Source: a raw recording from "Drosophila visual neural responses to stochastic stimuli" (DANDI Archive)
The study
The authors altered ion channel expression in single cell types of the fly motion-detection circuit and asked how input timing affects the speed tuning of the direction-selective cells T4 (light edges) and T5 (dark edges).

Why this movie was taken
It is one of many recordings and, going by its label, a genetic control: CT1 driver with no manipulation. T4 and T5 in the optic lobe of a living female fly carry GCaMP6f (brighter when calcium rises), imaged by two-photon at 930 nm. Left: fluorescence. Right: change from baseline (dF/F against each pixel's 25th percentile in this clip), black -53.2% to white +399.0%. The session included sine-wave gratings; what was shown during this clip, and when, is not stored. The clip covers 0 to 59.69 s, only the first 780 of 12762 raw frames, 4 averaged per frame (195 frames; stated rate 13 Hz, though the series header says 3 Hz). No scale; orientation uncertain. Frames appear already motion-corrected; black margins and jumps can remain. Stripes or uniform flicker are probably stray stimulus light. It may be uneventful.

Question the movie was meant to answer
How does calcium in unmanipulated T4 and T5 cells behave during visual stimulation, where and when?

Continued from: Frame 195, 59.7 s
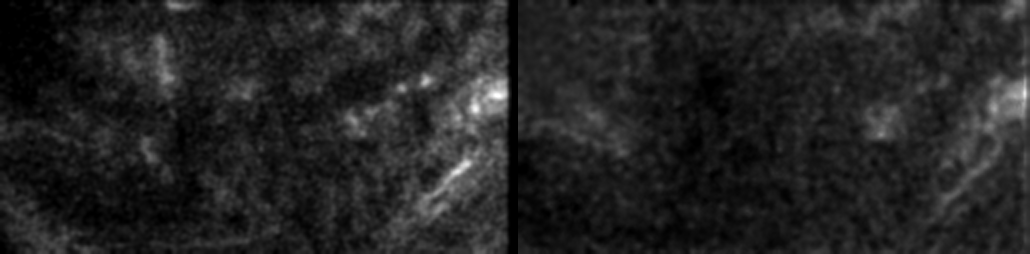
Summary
T4 and T5 compare differently delayed excitation and inhibition from neighbouring points in space, so that, from other work, each cell responds best to one direction of light-edge or dark-edge motion. Here their calcium rises in small groups of processes, several times as a travelling wave. After clusters near the oblique fibres respond at 9 to 11 s, a wave runs along one row toward the fibres at 12.0 to 12.9 s, and a weaker one follows at 24.0 to 24.9 s. In a deeper row, waves run the opposite way at 33.8 to 35.1 s and 46.2 to 47.1 s. Between waves some groups stay elevated for seconds: one across the quieter neuropil from 11.7 s until it dims by about 32 s, an isolated patch from 13 to 24 s, and a cluster near the fibres from 28.6 to 34 s. A strong rise at 36.9 s takes several seconds to fade. Quiet from 51 to 57 s precedes strong clusters and connected neurites at 57.2 to 59.4 s, in a pattern like that at 9 to 10.5 s. The apparent jump at 16.3 s is probably a registration error.

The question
The movie answers much of it. Unmanipulated T4/T5 calcium is local and rises in sequence along rows of processes, with transients from under a second to several seconds. Most of it is very probably visually driven: bursts occur at the same times in other control flies, waves run the same way at those times in two other CT1 controls, and faint background light rises near 9 to 12, 33 to 36 and 58 s and falls near 22 to 26 and 46 to 49 s. This fits bright and dark edges moving one way and then the other, although the stimulus itself is not stored. T4 would be expected to respond to the brightening and T5 to the dimming, but the movie cannot separate them, identify layers with certainty, or show speed tuning. No grating rhythm appears. Small local movements may affect a few onsets, but not the main sequence.

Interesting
First, neighbouring rows carry waves in opposite directions, each twice. In the lobula plate, T4 and T5 axons end in separate layers for front-to-back, back-to-front, upward and downward motion [PMC5582866], so the rows may be two such layers, each answering mainly its preferred direction. Confidence is moderate to high for the opposite waves and moderate for the layers. Edges of known direction and a layer marker would test it.

Second, a neurite brightens with its clusters from 57.2 s, and at 59.4 s one strand has faded with its cluster while another stays elevated beside a longer-lasting one. Calcium may rise throughout connected processes of individual cells. Confidence is moderate; sparse labelling and fast volumetric imaging could confirm the connections.

Third, some groups stay elevated for seconds after a wave passes, while others clear within about a second. The group across the quieter neuropil faded over many seconds after 11.7 s, over about 3 s after 35.1 s and within 1 s after 47.1 s. Persisting input or slow calcium clearance may differ between these occasions. Confidence is high that the time courses differ, low about why. Identical edges followed by a steady bright or dark screen, with voltage and calcium imaging, would separate these explanations.

